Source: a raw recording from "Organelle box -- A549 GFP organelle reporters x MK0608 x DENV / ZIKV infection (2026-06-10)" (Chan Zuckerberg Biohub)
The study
Live human A549 lung adenocarcinoma cells, each well carrying one GFP organelle marker and one mCherry virus reporter, are filmed with or without dengue or Zika virus, and with MK-0608 (an inhibitor of viral genome replication) or its solvent DMSO.

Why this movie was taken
It is one of 16 fields of well C1, dengue virus with DMSO only; the collection allows comparison with MK-0608-treated and uninfected wells. Fields of one well may overlap and are not independent replicates. Top left: GFP-SEC61B, marking the endoplasmic reticulum (maximum projection, perhaps not the cells' whole depth). Top right: label-free phase, one plane. Bottom left: mCherry pAL40, a dengue infection sensor; from general knowledge, not the record, such sensors are anchored in the endoplasmic reticulum and enter the nucleus if cut by the viral protease. Bottom right: merge, GFP green, mCherry magenta. Spinning-disk confocal, 0.352 µm per pixel, gamma 0.7, fixed contrast; the brightest parts can saturate. Only 4 frames, at 0, 6, 12 and 18 h after the first; filming began a few hours after virus was added, dose not given. Cells can move, divide or detach unseen between frames. Bleaching, drift and focus are uncorrected.

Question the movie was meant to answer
Do the distribution and brightness of the sensor and the endoplasmic reticulum marker, and the cells' appearance, change over 18 h, and in which cells?

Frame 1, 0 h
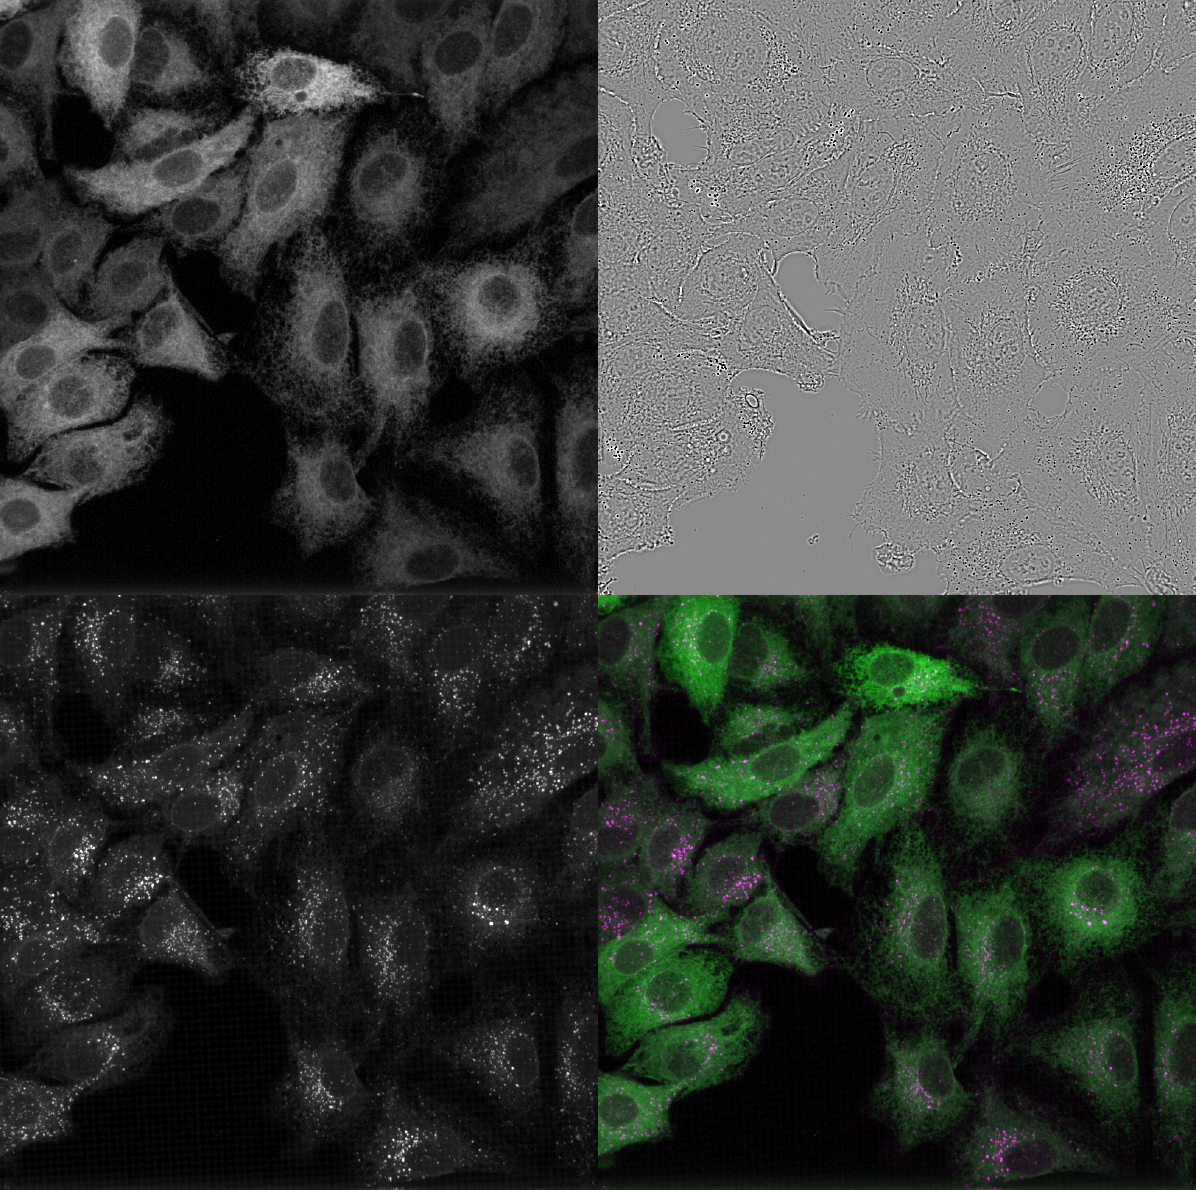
These A549 cells make GFP-SEC61B, which sits in the endoplasmic reticulum (ER) membrane, so it outlines the organelle that dengue takes over. In other work, dengue RNA is translated at the ER, the viral protease NS2B-NS3 cuts the polyprotein there, and the genome is copied in pockets of remodelled ER membrane. The pAL40 sensor is presumably tethered to the same membrane until that protease cuts it, freeing mCherry to enter the nucleus. With only DMSO present, replication is not blocked, so the film can show which cells reach that stage and whether their ER reorganises.

For now, the cells show no clear sign of infection. The ER fans out from the nuclear envelope into a fine peripheral network around dark nuclei, and its marker level varies widely between cells, probably from unequal expression. The sensor gives a dim cytoplasmic haze and many bright puncta, often clustered beside the nucleus, but no nucleus stands out above its cytoplasm. Those puncta are not a typical ER pattern; they may be lysosomes holding acid-resistant mCherry, or aggregates. In phase, most cells are flat and spread, bordering open gaps. A few hours after virus addition, this fits either uninfected cells or infections with too little protease to detect.

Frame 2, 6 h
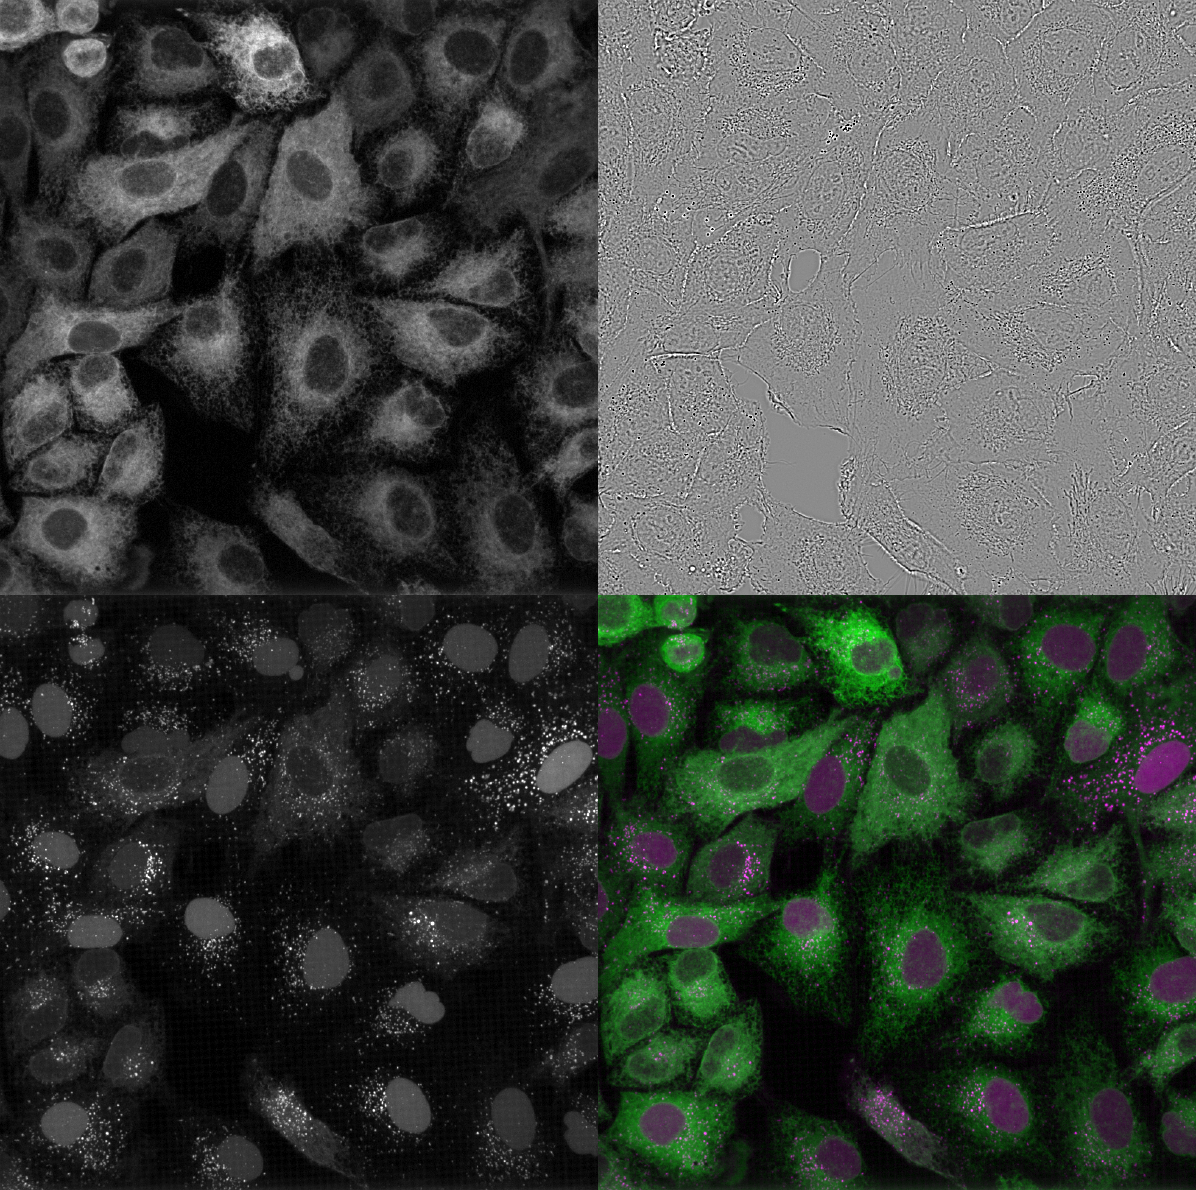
Dengue protease has probably become active in many of these cells, because the sensor's mCherry now fills about 60% of the nuclei, none of which stood out at 0 h; uninfected wells show no such shift. In those cells the cytoplasmic haze has dropped, as expected if NS2B-NS3 cuts the ER tether and freed mCherry is imported. Neighbours, including a compact cluster beside the gap, still have dim nuclei and a hazy cytoplasm, so they are uninfected, at an earlier stage or express little sensor. The brightest nucleus belongs to a cell rich in puncta, so its intensity may reflect sensor level as much as protease. Puncta persist beside positive nuclei, consistent with a pool the protease cannot release.

The ER remains a network. In several cells it is denser on one side of an indented nucleus, possibly early viral remodelling, but some sensor-negative cells show this too. Two small, rounded neighbours with compact ER and sensor-positive nuclei now lie where one SEC61B-bright cell lay before; they are probably recent daughters, which would mean infected cells can still divide, but early rounding from damage is possible and the division was not seen. Cells have migrated and the large gap has narrowed; most positive cells remain spread, so sensor activation precedes any obvious widespread cell damage.

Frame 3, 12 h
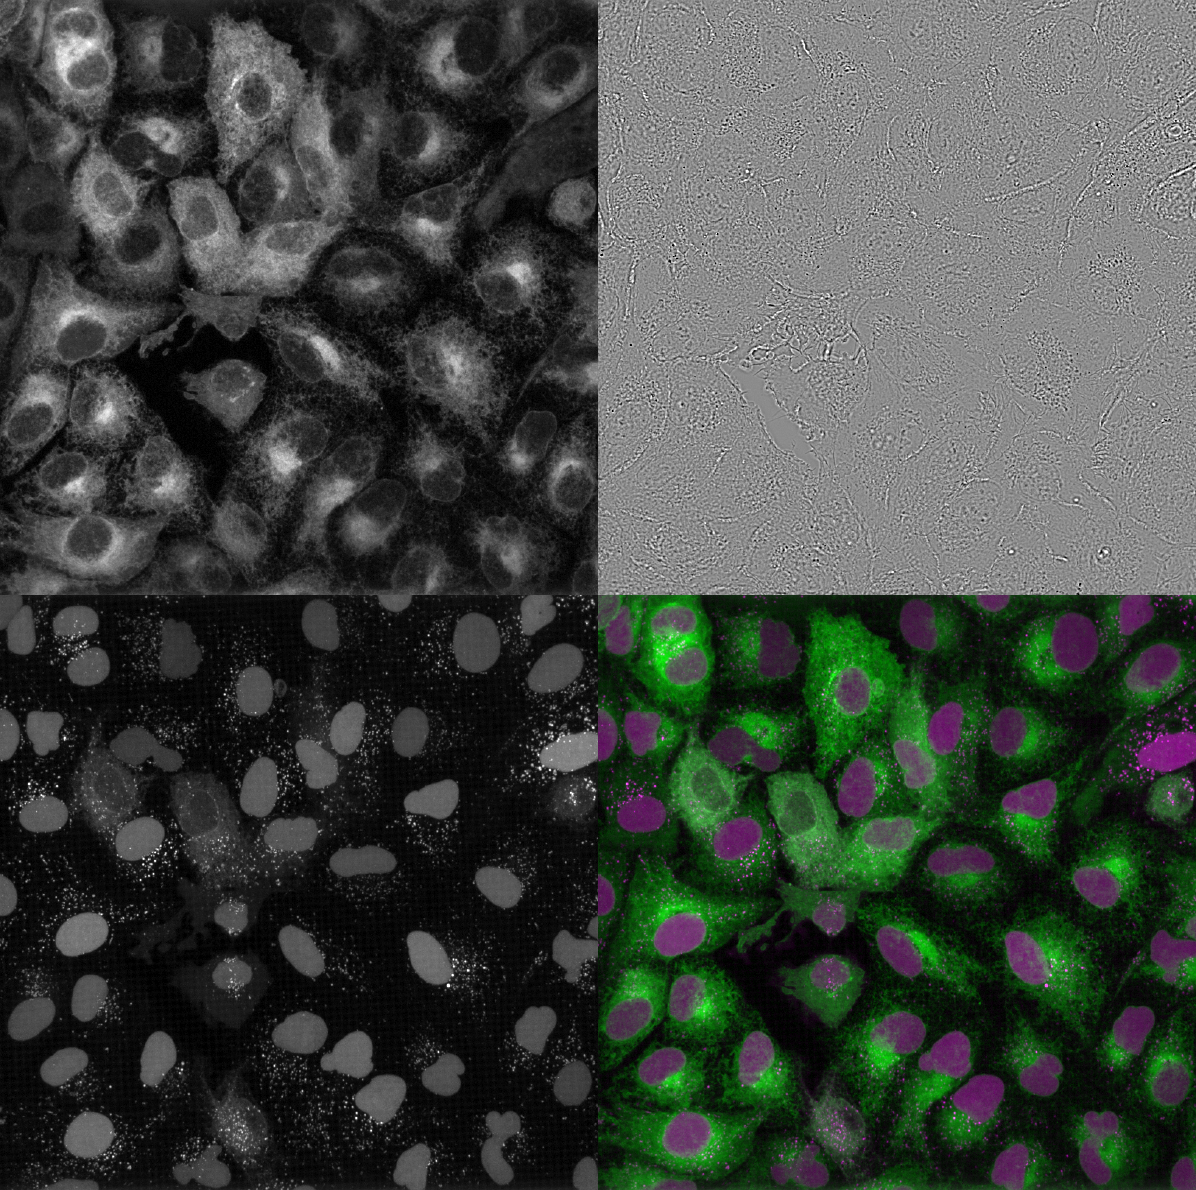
Sensor cleavage has spread to nearly the whole field: most nuclei now carry mCherry over a dark cytoplasm, including those in the compact cluster that was negative at 6 h. These could be slower first-round infections or some second-round spread; six-hour gaps cannot separate them. A few holdouts keep a hazy cytoplasm and dim nuclei. Two small cells facing each other across the gap show mCherry in both compartments. Their nuclei are as bright as many neighbours' but only about two-thirds the usual area, so they could be recent sisters still re-importing freed mCherry after mitosis; partial cleavage is the alternative, and no division was seen.

The ER has now reorganised too. In many positive cells, SEC61B concentrates in a dense patch against one side of the nucleus, often where it is indented, leaving a sparser periphery. The clearest holdouts keep a more even ER, which strengthens the link to infection that 6 h left doubtful. In other work, flaviviruses gather ER-derived replication membranes beside the nucleus (PMC10754076), probably the process here, though SEC61B cannot show replication itself. Cells mostly remain attached and spread.

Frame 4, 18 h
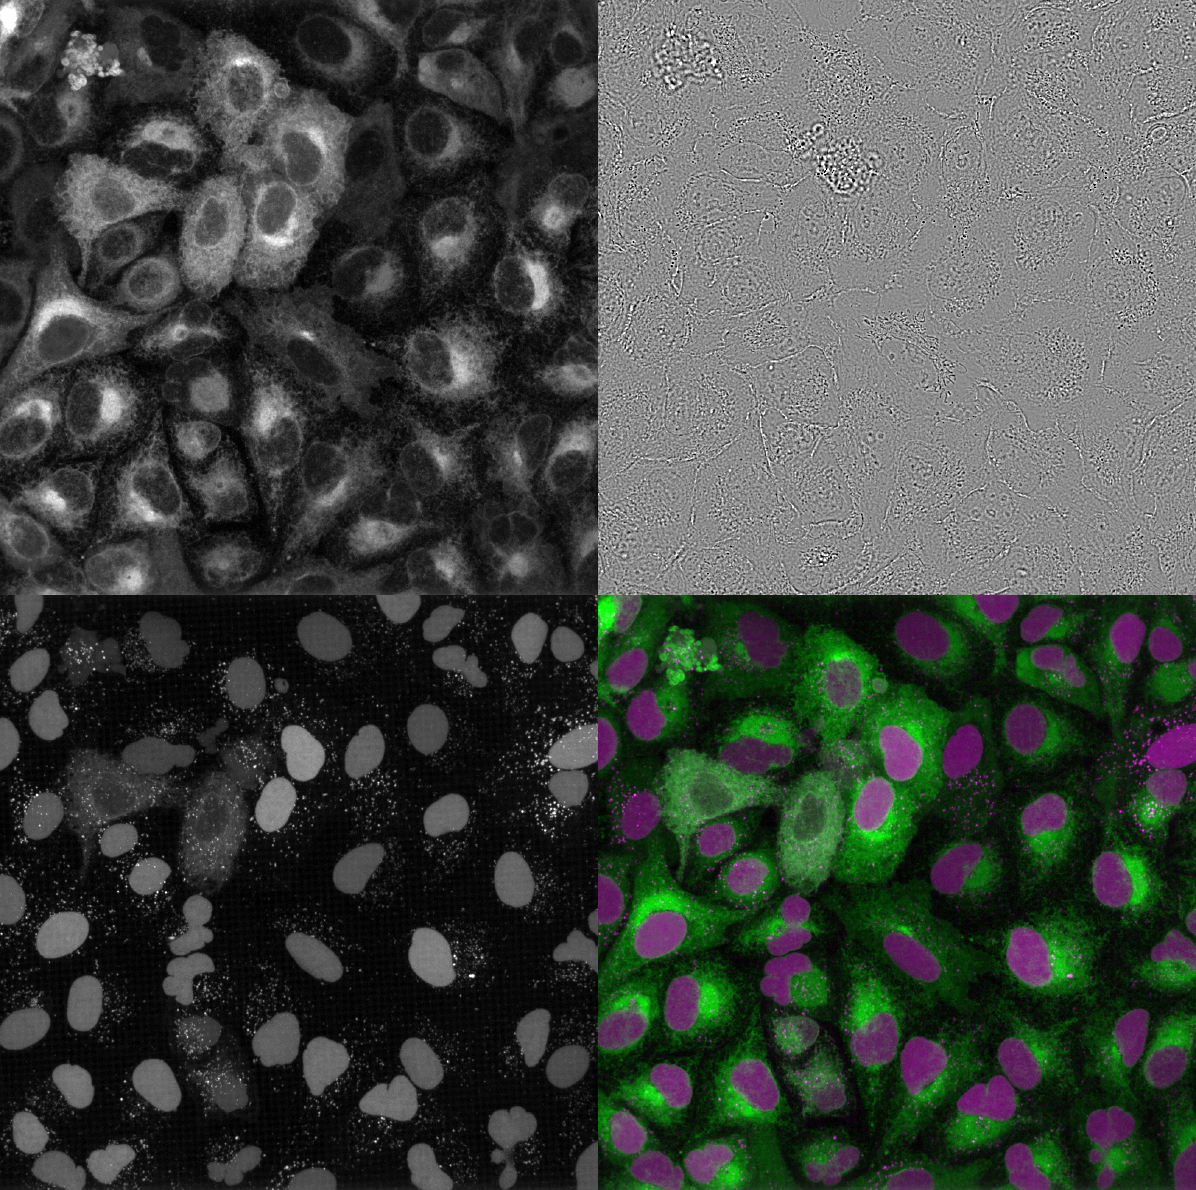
Sensor cleavage is now nearly complete, and ER reorganisation has deepened. Two cells that at 12 h probably had positive nuclei over a still hazy cytoplasm now appear to carry some of the brightest nuclei over dark cytoplasm, with a SEC61B crescent where their ER had been more even. If their identities are right, the protease caught up late on an abundant sensor pool, so nuclear brightness partly reports sensor expression rather than infection level. Two neighbouring holdouts keep hazy cytoplasm, dim nuclei and an evenly spread ER, despite being surrounded by positive cells; they may be uninfected or delayed. Two small cells by the former gap are intermediate, with moderately bright nuclei and residual haze.

Elsewhere, compact ER masses press into curved or lobed nuclei. Growing replication membranes might deform them, but lobed nuclei also occur in MK-0608-treated, virus-exposed cells with little dense ER, so mitotic errors or ordinary variation remain possible.

One cell has broken into SEC61B-bright blebs that also hold mCherry, near where a sensor-positive nuclear pair sharing dense ER lay at 12 h. Phase shows a second granular clump, so some cells have probably died. Infection may be the cause, but this field alone cannot show that. Most positive cells remain attached, and migrating cells have closed the gap almost entirely.

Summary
In other work, dengue makes its proteins and copies its genome at the ER, where its protease should also cut the membrane-tethered sensor and free mCherry to enter the nucleus. At 0 h the A549 cells showed no nuclear sensor, only a cytoplasmic haze and puncta, with SEC61B in a spread ER network. By 6 h mCherry filled about 60% of nuclei, while neighbours kept their haze, so infections were probably advancing at different rates. By 12 h most nuclei were positive and SEC61B had gathered into dense patches beside many of them, probably the ER regions remodelled by the virus. Sensor cleavage therefore became visible before marked ER reorganisation here, though six-hour intervals blur the order and another field of this well already had some dense patches at 6 h. By 18 h the dense ER was more pronounced. Two clear holdouts remained, and a pair of small cells near the former gap looked intermediate. Cells had nearly closed the gap, and one had broken into blebs.

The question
The movie largely answers it. Sensor relocation is clear: compare 0 h with 6 and 12 h, when mCherry leaves the cytoplasm for the nucleus in most cells. SEC61B redistributes at 12 and 18 h, mainly in sensor-positive cells, while the two holdouts keep an even ER. Its brightest regions rose by about half over 18 h, though total marker per cell was not measured. Phase shows most cells attached and spread, with a granular patch over a rounded pair at 6 h and two clumps at 18 h. Two uninfected fields showed neither the nuclear shift nor brighter ER patches. Two MK-0608-treated infected fields shifted their sensor later, mostly between 6 and 18 h, without comparable bright ER patches. So relocation depends on infection, and strong ER condensation probably needs genome replication, whereas some protease activity appears despite the drug. These are few fields from single wells, and cells cannot be followed securely.

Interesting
1. MK-0608 delays sensor cleavage but seems to prevent most ER condensation. Protease translated from incoming genomes, or incompletely blocked replication, may suffice to cut the sensor, while ER remodelling needs more viral protein. Confidence is moderate. Measure NS3, viral RNA and SEC61B in the same cells across drug doses.

2. Lobed or fragmented nuclei are conspicuous at 12 and 18 h, often beside dense ER, although a few were already lobed at 6 h and similar shapes occur under MK-0608. ER masses may deform nuclei, or mitosis may fail. I am confident of the shapes, not the mechanism. Film chromatin and lamin every few minutes, with MK-0608 and uninfected controls.

3. The two neighbouring holdouts stay negative at 12 and 18 h, if they are the same cells, despite infected surroundings. Related cells might share resistance, or they may simply have escaped infection or been infected late. Confidence is low. Track lineages, then stain for NS3, double-stranded RNA and interferon-induced proteins. Sensor puncta also dim by 18 h, but so they do in an uninfected field, so bleaching or dilution by division may explain much of that.

